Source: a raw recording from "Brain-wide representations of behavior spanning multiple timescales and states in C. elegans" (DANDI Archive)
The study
The authors image calcium in neurons across the head of freely crawling adult C. elegans while measuring locomotion and feeding, and ask how neurons represent behaviour, over which timescales, and how this depends on the animal's state.

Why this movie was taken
It is one baseline recording of many, with no stimulus, and was not chosen for what it shows. The worm is a young adult of NeuroPAL strain SWF702. Spots are neuronal nuclei. Left: GCaMP (brighter when calcium rises) as recorded, turning with the head. Top right: GCaMP centred and rotated to hold the head roughly still; the nose may face either side. Bottom right: calcium-insensitive red nuclear markers, aligned alike; changes shared with it are motion or focus. Spinning-disk confocal, maximum projection over depth, so nuclei at different depths overlap; lightly smoothed. One volume per 0.6 s, 100 frames, 0 to 59.53 s, from a recording of about 16 min. Pixels 0.36 µm. Contrast is fixed through the movie; motion (beyond the alignment) and bleaching are uncorrected, and fast movement smears nuclei. Neurons are not identified; the picture may be rotated or mirrored. Separately recorded reversals (backward crawling): 4.8–6.0, 14.4–24.7, 27.7–28.9, 40.9–43.3, 45.1–51.1 and 54.7–59.5 s.

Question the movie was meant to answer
Does GCaMP brightness of individual nuclei change over the minute, and do any changes relate in time to the worm's behaviour?

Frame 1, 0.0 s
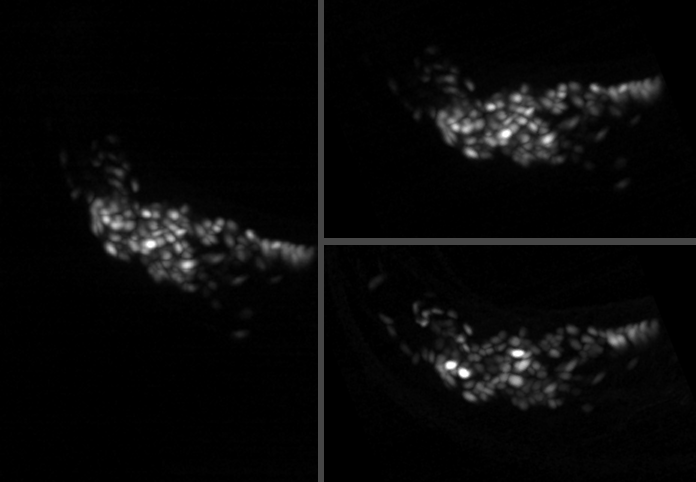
The crawling worm's head holds much of its roughly 300-neuron nervous system, with cell bodies packed into ganglia around the nerve ring, where most synapses between head neurons lie. The crowded mass of nuclei is these ganglia. The sparser nuclei beyond it probably lie toward the nose, and the tight row at the opposite end is probably retrovesicular ganglion and ventral cord neurons, which would make that side ventral.

Sensory neurons and interneurons here feed command and motor neurons that set crawling direction and head bending. From other work, AVA and its partners rise during reversals, while AVB and RIB are more active in forward crawling. Depolarisation admits calcium, which brightens GCaMP; the nuclear signal follows the cell's electrical activity smoothed and delayed. With no stimulus, the recording asks how this self-generated activity tracks behaviour.

No reversal is logged until 4.8 s, so the worm is probably crawling forward or pausing, with its head curved toward the presumed ventral side. A few nuclei in the ganglia outshine their neighbours in GCaMP, and the brightest are not the brightest red-marker nuclei. That may reflect high calcium, but uneven GCaMP expression or overlapping nuclei could do the same; only changes over time can separate these.

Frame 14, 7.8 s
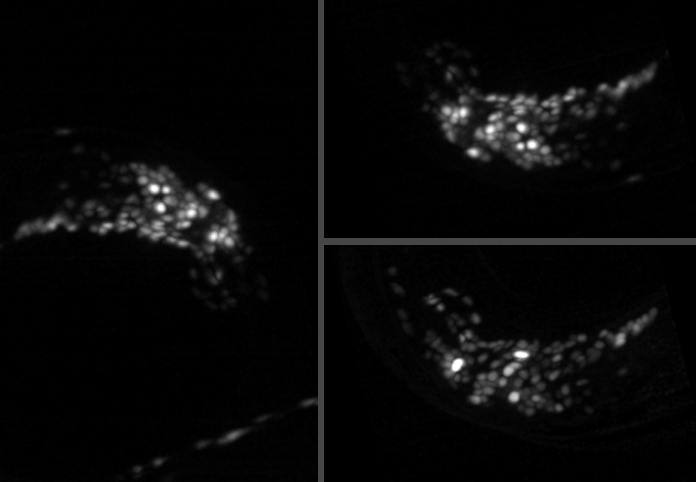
The worm works its way into a deep, probably ventral, omega-like turn in three ventral swings separated by two swings back. Its head turns about 100° ventrally by 1.8 s, swings back by roughly half of that by 3.0 s, and turns ventrally again by 4.8 s. It swings back about 50° during the brief logged reversal (4.8-6.0 s), then ventrally once more, and by 6.6 s the body forms a C. At 7.8 s the nose points toward another stretch of its own body, whose row of nuclei crosses the field. The ganglionic row continues into a long single-file chain on the inside of the bend, strengthening its identification as ventral nerve cord.

Such bends require stronger ventral than dorsal muscle contraction; in other work, SMDV and RIV neurons contribute. The bend began before the reversal, so that reversal did not start it. The swing back at 3.0 s could be a retreat too short to be logged.

In the posterior ganglia a bright nucleus and, more strongly, its bright neighbour on the ventral side gain GCaMP over these 8 s, the neighbour by about half, with steady red signal, so their calcium probably rises as the turn proceeds. The nucleus on the dorsal edge of the anterior ganglia gains less. Motion hides these cells in some volumes, and no clear reversal-locked change stands out.

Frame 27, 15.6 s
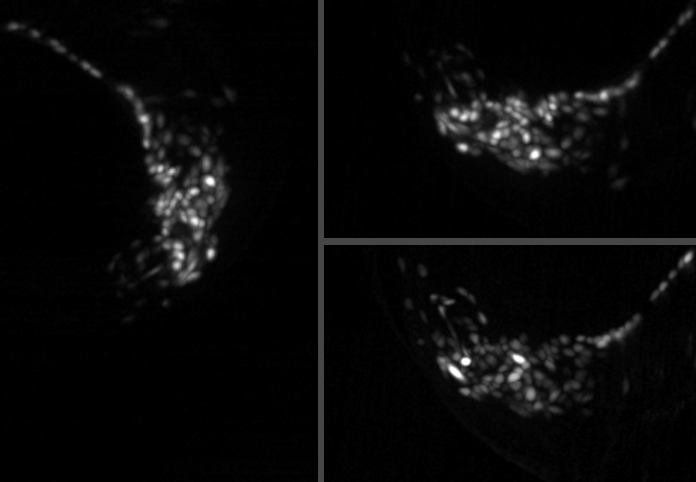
The worm carries its ventral turn through, then begins backing out as the next reversal starts. Its heading changes little until about 10.2 s, then swings farther ventrally until 14.4 s. Another stretch of its body passes inside the bend: a single row of nuclei first, then a many-stranded, motion-smeared group at 12.0 s, then nothing beside the head by 13.2 s. Ventral cord followed by tail ganglia fits this order and a nearly closed omega-like loop. The logged reversal begins at 14.4 s, and by 15.6 s the head has rotated partly back, as expected if the anterior body is being drawn back along its path.

Two nuclei that shine in GCaMP through the turn dim as forward crawling ends. The bright neighbour of the posterior nucleus holds steady to 13.2 s and has lost about a quarter by 15.6 s; the dorsal-edge nucleus, brightest at 13.8 s, loses about as much. Neither changes comparably in red, so their calcium is probably falling, as expected of cells more active in forward crawling; motion blur at 15.0 s limits the exact timing. The posterior bright nucleus itself stays at the display ceiling. No AVA-like rise stands out 1.2 s into the reversal.

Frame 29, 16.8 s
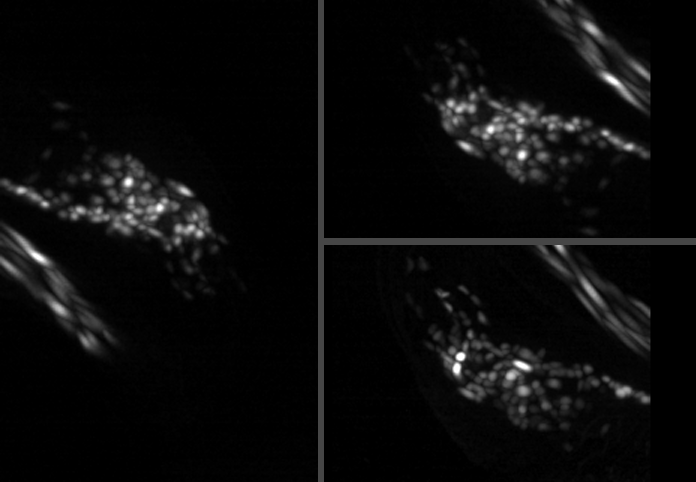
The reversal is unbending the worm's neck quickly. Within 1.2 s the head swings about 85° dorsally, and the ventral cord behind the ganglia goes from a ventral curve to a nearly straight line. The nose alone stays hooked ventrally. Backing up, with the tail leading, should draw the anterior body out of its bend; relaxing ventral muscle and contracting dorsal muscle probably contribute.

By 16.8 s another body region is passing the ventral side of the head, its nuclei drawn into parallel streaks. The streaks appear in GCaMP and red alike, so they reflect rapid movement, not calcium. The group has the many strands of the one that slid past at 12.0 s during forward crawling, so it is probably the tail returning as the path is retraced.

The posterior bright nucleus keeps its GCaMP through the reversal onset. The dorsal-edge nucleus and the posterior nucleus's neighbour do not: both are a third or more below their pre-reversal level, with steady red signal, which fits forward-related calcium draining away. The mid-ganglionic nucleus is slightly brighter than just before backing, a change still small enough for refocusing. At 2.4 s into backing, no convincing AVA-like rise is visible.

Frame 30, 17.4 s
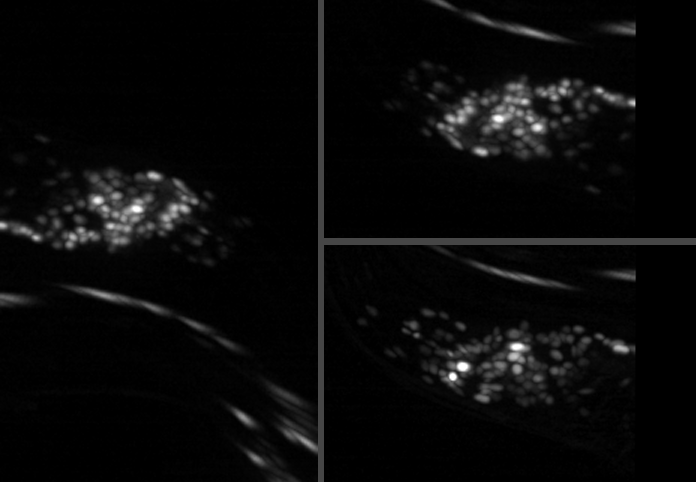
The worm's tail is now probably sweeping past its head as backing continues. At 16.8 s the dense, many-stranded group of nuclei lay beside the neck. By 17.4 s a similar group lies beyond the nose, and a thinner row, probably ventral cord, trails past the ganglia. This is the order seen in forward crawling near 10-12 s run backward, as a tail leading with cord following would produce, so mere sideways sweeping of cord is unlikely. The passing nuclei are streaked in both channels, whereas those in the head are fairly sharp, so the posterior body is moving much faster.

The anterior head is unbending too: the ventral hook of the nose has opened substantially, probably as ventral head muscles relax and dorsal ones contract.

The mid-ganglionic nucleus now outshines the posterior bright one in GCaMP, with no matching red gain. Its calcium is probably rising 3 s into the reversal, while the posterior nucleus has begun to dim and its neighbour stays low. Rising and falling cells side by side are hard to explain by bleaching or a shared focus shift, though overlap within the projection remains possible.

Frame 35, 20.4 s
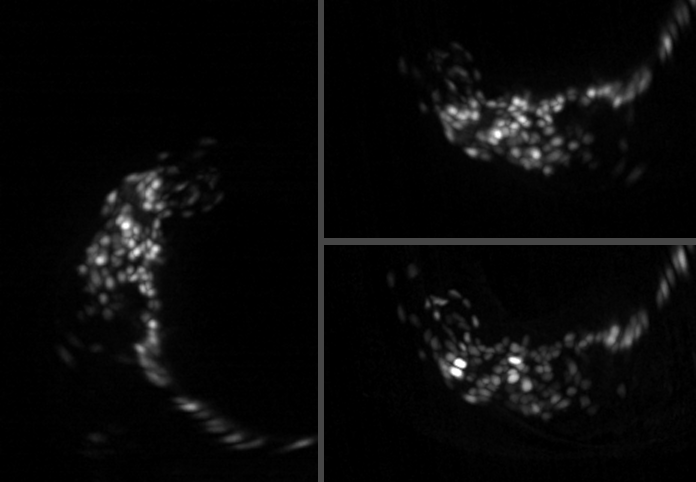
The worm keeps backing and, between 19.2 and 19.8 s, takes on a new ventral bend. The posterior body leaves the field first, while the head holds its posture. The neck and cord then curve ventrally, and by 20.4 s the nose is hooked again. Backward bending waves are known to travel from tail to head (PMC5780044), so this bend probably arrives from behind, driven by A-type motor neurons under AVA-type command. The head's swing toward its dorsal side while the neck bends ventrally fits a head drawn backward along a curved path.

After the many-stranded group, the passing body shows a compact cluster beside a single row, then the row alone. This retraces, in reverse, what slid past near 10-12 s, so the tail leads and cord follows.

A new nucleus now brightens on the ventral edge of the ganglia, just ventral to a strongly red nucleus: its GCaMP climbs from 18.6 s and is up about 40% by 20.4 s with steady red signal, so its calcium is probably rising, 4-6 s into backing. The mid-ganglionic nucleus stays among the brightest. The posterior bright nucleus keeps dimming and the dorsal-edge nucleus has lost about half its pre-reversal signal, so calcium appears to shift between groups of cells during sustained backing.

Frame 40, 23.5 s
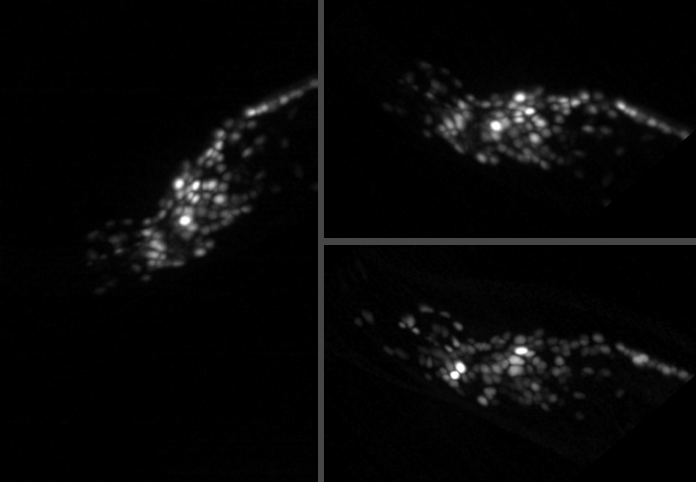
The backing worm is replacing its ventral neck bend with a dorsal one. The cord behind the ganglia goes from ventrally curved to nearly level by 21.6 s, then slants dorsally by 22.8-23.5 s, while the head swings far dorsally. The nose hook opens only partly and later than the cord straightens, so this order supports a backward wave arriving from behind, presumably as dorsal A-type motor neurons take over from ventral ones. By 22.8 s the cord nuclei are much less streaked, so the anterior body has probably slowed.

The ventral-edge nucleus keeps climbing and nears the display ceiling by 23.5 s, at almost twice its pre-reversal GCaMP, with steady red signal. Its rise began under the ventral neck bend and continues under the dorsal one, so it follows the prolonged backing better than the bend. The mid-ganglionic nucleus is at the ceiling too and about a third brighter overall than just before the reversal. The posterior bright nucleus has levelled off at roughly 60% of its pre-reversal signal or less, and its neighbour is at about a third. Opposite, sustained changes in nearby cells favour calcium over focus. Other work finds neurons of both signs of velocity tuning in the head (PMC8439659).

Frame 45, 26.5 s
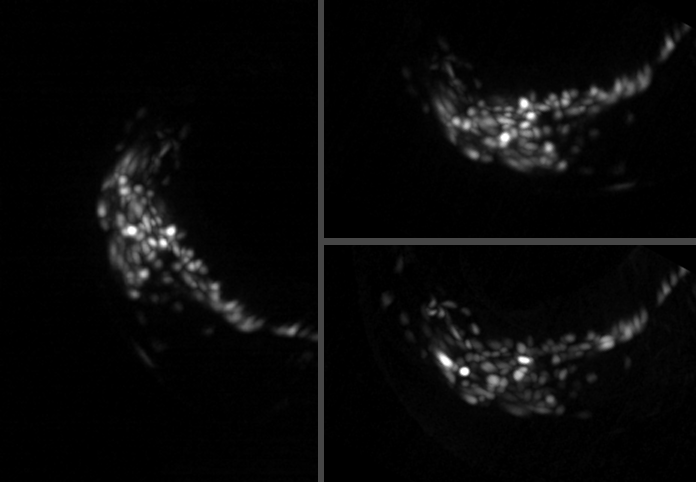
The worm ends its reversal at 24.7 s and goes straight into a fast ventral turn. Backing first deepens the dorsal slant of the cord. Within one volume, by 25.3 s, the neck flips ventrally and the nose hooks, and by 26.5 s head and cord form a deep C with the cord on its inside. At 25.3 s the cord is far more smeared than the ganglia in both channels, so the neck is sweeping while the ganglia move less. Ventral turns commonly follow reversals; in other work SMDV and RIV help drive them, and probably ventral neck muscle contracts strongly here as dorsal muscle relaxes.

The ventral-edge and mid-ganglionic nuclei stay at the display ceiling in GCaMP 1.8 s past the reversal's end, so neither drops at the switch. That does not argue against a reversal signal: AVA calcium, for example, is known to peak around the end of backing and then decay slowly (PMC8439659). The ventral-edge nucleus brightened before this turn, so the turn did not trigger it. The posterior bright nucleus and its neighbour remain dim, not yet recovering with renewed forward movement. No new nucleus clearly lights up with the turn, though crowding could hide one.

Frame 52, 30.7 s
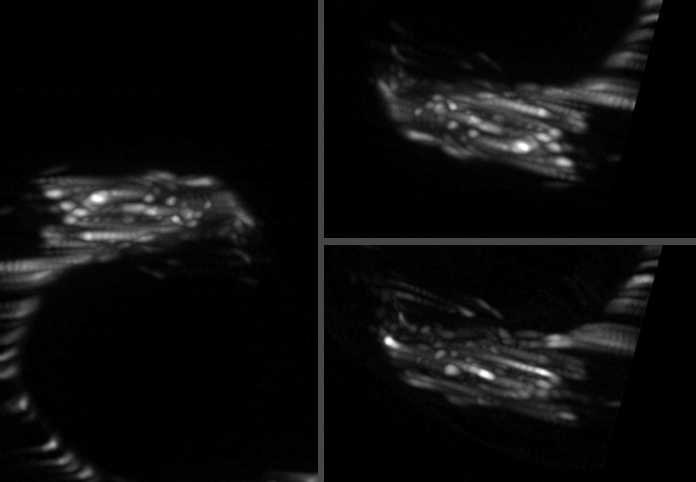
The worm's ventral turn is interrupted by a brief reversal, then resumes and deepens. The nose swings ventrally until 27.7 s, when backing begins. By 28.9 s the head has rotated back dorsally and the cord is almost straight, as at 16.8 s, which fits the anterior body being drawn out of its bend. Within two volumes of forward movement resuming, the neck curls ventrally again, and by 30.7 s the nose points well past its earlier heading. The persistent ventral bias suggests that the head-bending drive outlasted the reversal, perhaps through SMDV and RIV, while command neurons switched direction.

The mid-ganglionic and ventral-edge nuclei stay at or near the display ceiling in GCaMP before, during and after this reversal, through 30.1 s. Constantly high expression cannot explain the ventral-edge nucleus, which was dim until about 19 s. Its signal more probably reports the preceding long reversal and fades slowly, topped up by this short one; activity sustained through the turn is also possible. The posterior bright nucleus is still well below its level before the long reversal. At 30.7 s rapid motion streaks head and cord in both channels, so the ventral-edge nucleus's apparent dimming is not evidence of falling calcium.

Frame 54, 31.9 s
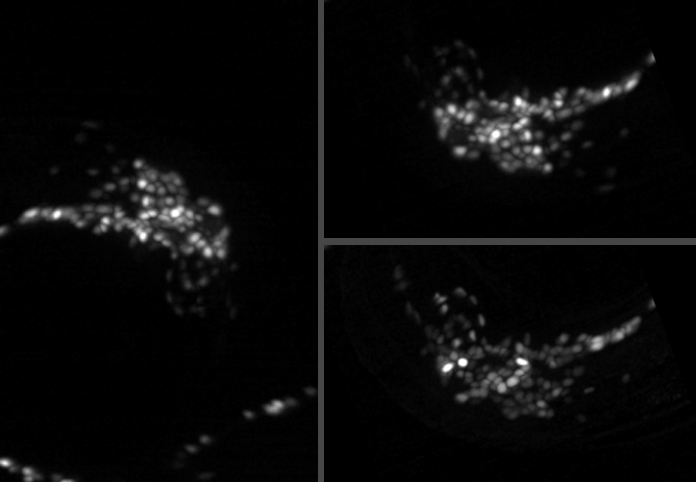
The worm stays in its ventral turn with no reversal logged, and the sharpest bend now lies toward the nose. At 30.7 s the neck cord turned steeply away from the ganglia; by 31.9 s it runs back in a shallow ventral curve, while the nose is hooked almost at a right angle. This fits forward crawling carrying the earlier bend backward while ventral head muscles hold or renew flexion in front, probably under SMDV and RIV drive. Two stretches of nuclei now lie on the inside of the bend, and the nose points toward one, so the body probably forms another omega-like loop. Nuclei sharpen in both channels, so the head has slowed.

The mid-ganglionic nucleus is still the brightest in GCaMP. The ventral-edge nucleus is again distinct, without comparable red brightness, supporting motion as the cause of its dimming at 30.7 s; it is just leaving the display ceiling, as a slowly decaying signal would. Meanwhile the posterior bright nucleus and its neighbour have regained part of the GCaMP they lost during the long reversal. The forward-associated cells are thus recovering while the reversal-associated ones are still bright, so the two groups do not swap in one step. No new turn-related rise is clear.

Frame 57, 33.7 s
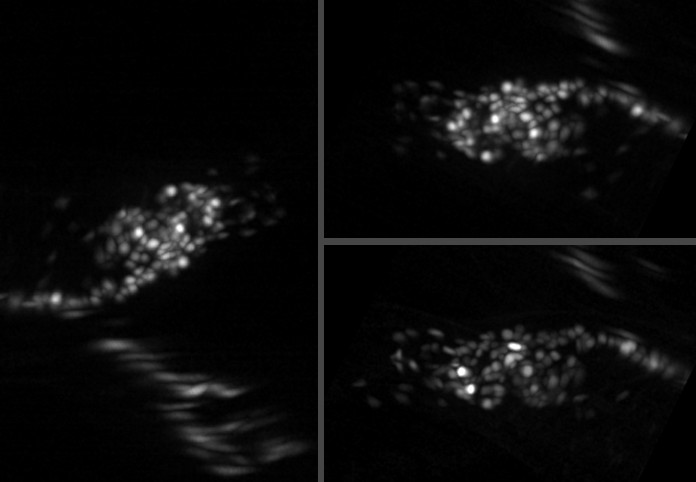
The worm abandons its deep ventral turn and reorients dorsally. The nose hook opens within one volume, by 32.5 s, as the cord behind it straightens; the head then keeps swinging, and by 33.7 s the neck bends dorsally. Ventral head muscles have probably relaxed as dorsal ones contract, perhaps with SMDD-type drive replacing the ventral drive. The unbending resembles that at 16.8 s, but no reversal is logged and mean velocity is forward, so this is recovery from a turn while crawling forward.

Posterior body passes the ventral side of the head: single rows and a compact cluster, then a many-stranded group, streaked in both channels while head nuclei are sharper. This is the cord-then-tail order of the earlier forward turn near 10-12 s.

Calcium is shifting from the reversal-associated cells to the forward-associated ones. The ventral-edge nucleus loses about a fifth of its GCaMP between 31.9 and 33.7 s, and the mid-ganglionic nucleus weakens slightly. The posterior bright nucleus is conspicuous again, nearly matching the mid-ganglionic one, and its neighbour and the dorsal-edge nucleus brighten too, without comparable red gains. Some rearrangement comes with the unbending, but changes of opposite sign at once suggest real activity.

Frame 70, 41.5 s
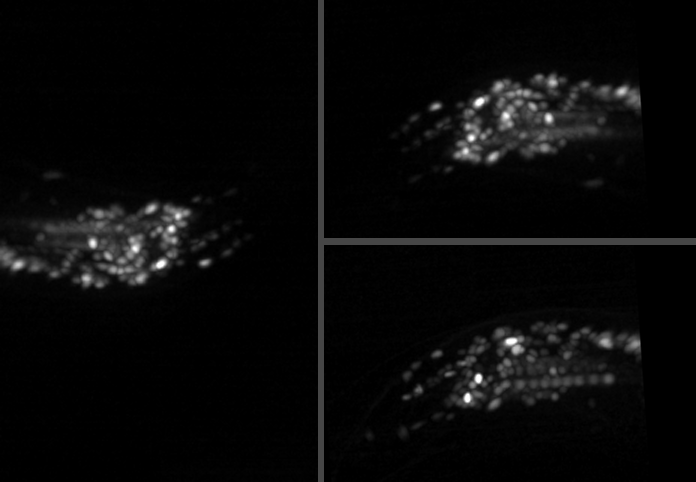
The worm finishes its turn, crawls forward for several seconds, then starts a reversal at 40.9 s. The neck is almost straight by 34.9 s and the head swings ventrally by 37.3 s. A dorsal bend then appears at the nose by 38.5-39.1 s and lies in the neck by 40.3 s, with the ventral cord on its outside. This front-to-back order suits a forward wave, probably driven by head motor neurons and then B-type motor neurons. By 41.5 s the cord is nearly level and the nose bends dorsally again, as if the anterior body were retracing its path. Evenly spaced red-marker beads, matched by GCaMP streaks, are probably repeated images of moving tissue as the body is pulled back.

The ventral-edge nucleus fades during this run to close to its level before the long reversal. A different nucleus, roughly 8 µm nearer the nose on the same edge, brightens instead: this anterior-ventral nucleus rises from about 35.5 s and reaches the display ceiling by 37.9 s, before the dorsal bend, with steady red signal. Forward crawling therefore fits its rise better than dorsal bending. The posterior bright nucleus, its neighbour and the dorsal-edge nucleus are also bright, and the mid-ganglionic nucleus falls to its lowest level so far. By 41.5 s, just after backing starts, the neighbour has already lost about a third of its GCaMP.

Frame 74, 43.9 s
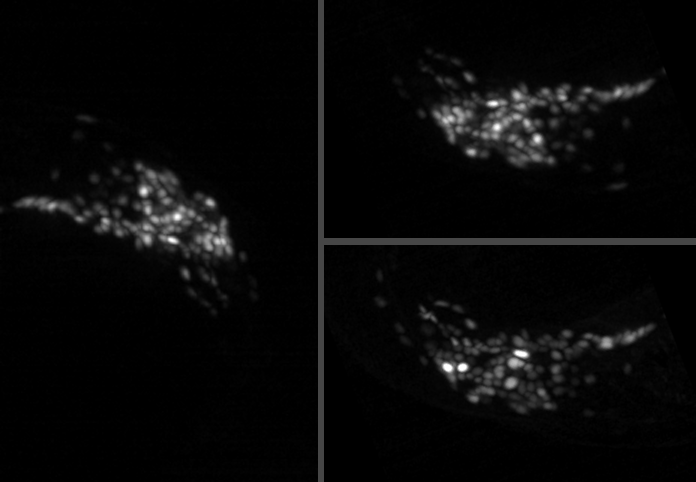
The worm swaps its dorsal head bend for a ventral one before the reversal ends at 43.3 s, then keeps turning ventrally. The head and neck are almost straight by 42.1 s; the nose hooks ventrally by 42.7 s while the cord is still nearly level, and the cord behind bends ventrally only at 43.3 s. This front-first order does not suit a simple backward wave arriving from the tail. More likely, ventral head motor drive, perhaps from SMDV and RIV, is added to late backing and starts the turn early. The bead row seen at 41.5 s is gone by the next volume, which supports its being a motion effect.

The anterior-ventral nucleus stays bright in GCaMP as the bend switches from dorsal to ventral, so its activity is not tied simply to dorsal bending; it drifts down by about a tenth as backing goes on. The dorsal-edge nucleus loses about a third. The ventral-edge nucleus, which lit up in the 10 s reversal, stays dim throughout this 2.4 s one. If it reports backing, it needs more than a short bout. The mid-ganglionic nucleus gains only slightly, and smearing at 43.3 s limits finer comparison. No nucleus clearly switches as backing ends.

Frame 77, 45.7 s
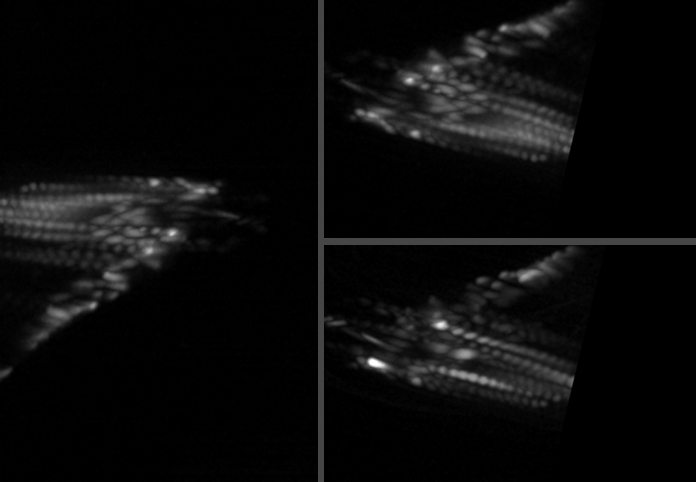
The worm's brief forward phase gives way to another reversal at 45.1 s, and backing starts abruptly. Until 44.5 s the ventral nose hook deepens slightly, as if ventral head muscles are still contracting. At 45.1 s the cord behind the ganglia is smeared across the body axis while ganglionic nuclei stay fairly sharp, so the neck moves first, as expected if backward drive, probably AVA-type command acting through A-type motor neurons, pulls from behind. At 45.7 s the cord slants steeply ventrally to the head, but motion distorts that volume too much to tell whether the neck has bent further.

At 45.7 s many head nuclei become rows of beads in both channels, probably successive images as the head is pulled rapidly backward during one volume. Similar beads appeared just after the 40.9 s reversal began, supporting that interpretation.

The anterior-ventral, mid-ganglionic and posterior bright nuclei stay bright in GCaMP through 45.1 s, and the ventral-edge nucleus is still dim, with no clear switch at onset. At 45.7 s smearing prevents a calcium reading, so an early AVA-like rise cannot be judged.

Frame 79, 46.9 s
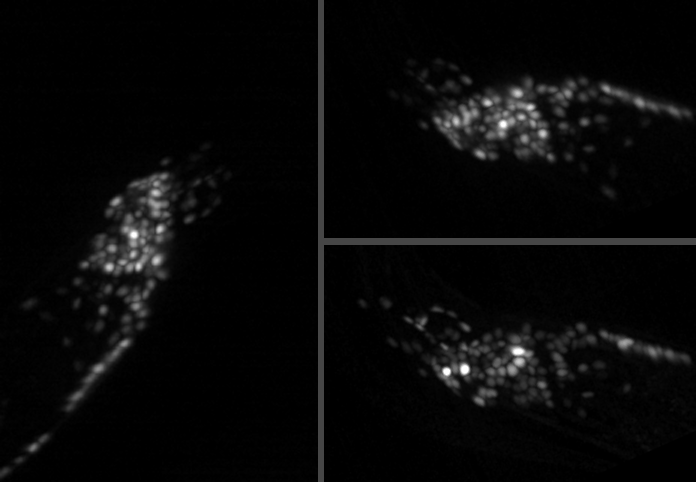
The worm is still backing, and its anterior body settles out of the jerk at 45.7 s. By 46.3 s the ganglia and ventral cord lie almost in line, and by 46.9 s the cord slants slightly dorsally while the nose stays hooked ventrally. The head has swung more than 50° dorsally since 45.7 s, while the cord's heading barely changes. This fits the body being drawn back out of its ventral turn, probably with dorsal A-type motor neurons taking over behind the head as ventral head muscles keep the nose flexed.

Nuclei are sharp in both channels again, so calcium can be compared. The mid-ganglionic nucleus is clearly the brightest in GCaMP, slightly above its level just before backing, without matching red brightness. The anterior-ventral nucleus, at its ceiling in the forward run, has lost about a quarter since 45.1 s. The ventral-edge nucleus is only starting to emerge. The anterior-ventral cell's fall and the mid-ganglionic cell's gain repeat the signs seen in the long reversal, which supports opposite links to crawling direction. Both changes are gradual, so neither is a step at onset.

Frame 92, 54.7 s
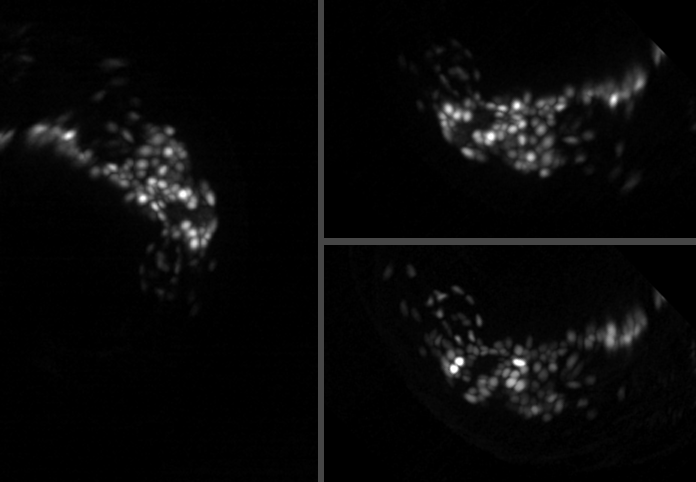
The worm completes its reversal and again goes straight into a ventral turn, repeating the sequence near 24.7 s. The neck's dorsal bend deepens through late backing to 50.5 s, while the nose hook partly opens. Between 51.1 and 51.7 s, as the reversal ends, the cord flips to a ventral bend and the head swings far ventrally. The nose then hooks more tightly until backing is logged again at 54.7 s. Dorsal A-type drive probably yields to ventral head and neck drive.

The ventral-edge nucleus brightens in GCaMP from 47.5 s and nears the display ceiling by 50.5 s, more than half above its 46 s level, without matching red gain. This is its second large rise, and like the first it comes a few seconds into a long reversal and outlasts it, staying high through the ventral turn. The mid-ganglionic nucleus also peaks late in backing and eases afterwards. The anterior-ventral nucleus falls to less than half its forward-run level, and no posterior nucleus now stands out. The same groups of cells have thus changed in the same directions as in the long reversal.

The brightest anterior ganglionic nuclei gain about a third between 51.1 and 54.7 s. They may be turn-related, like SMDV or RIV in other work, but crowding at the hooked nose could contribute.

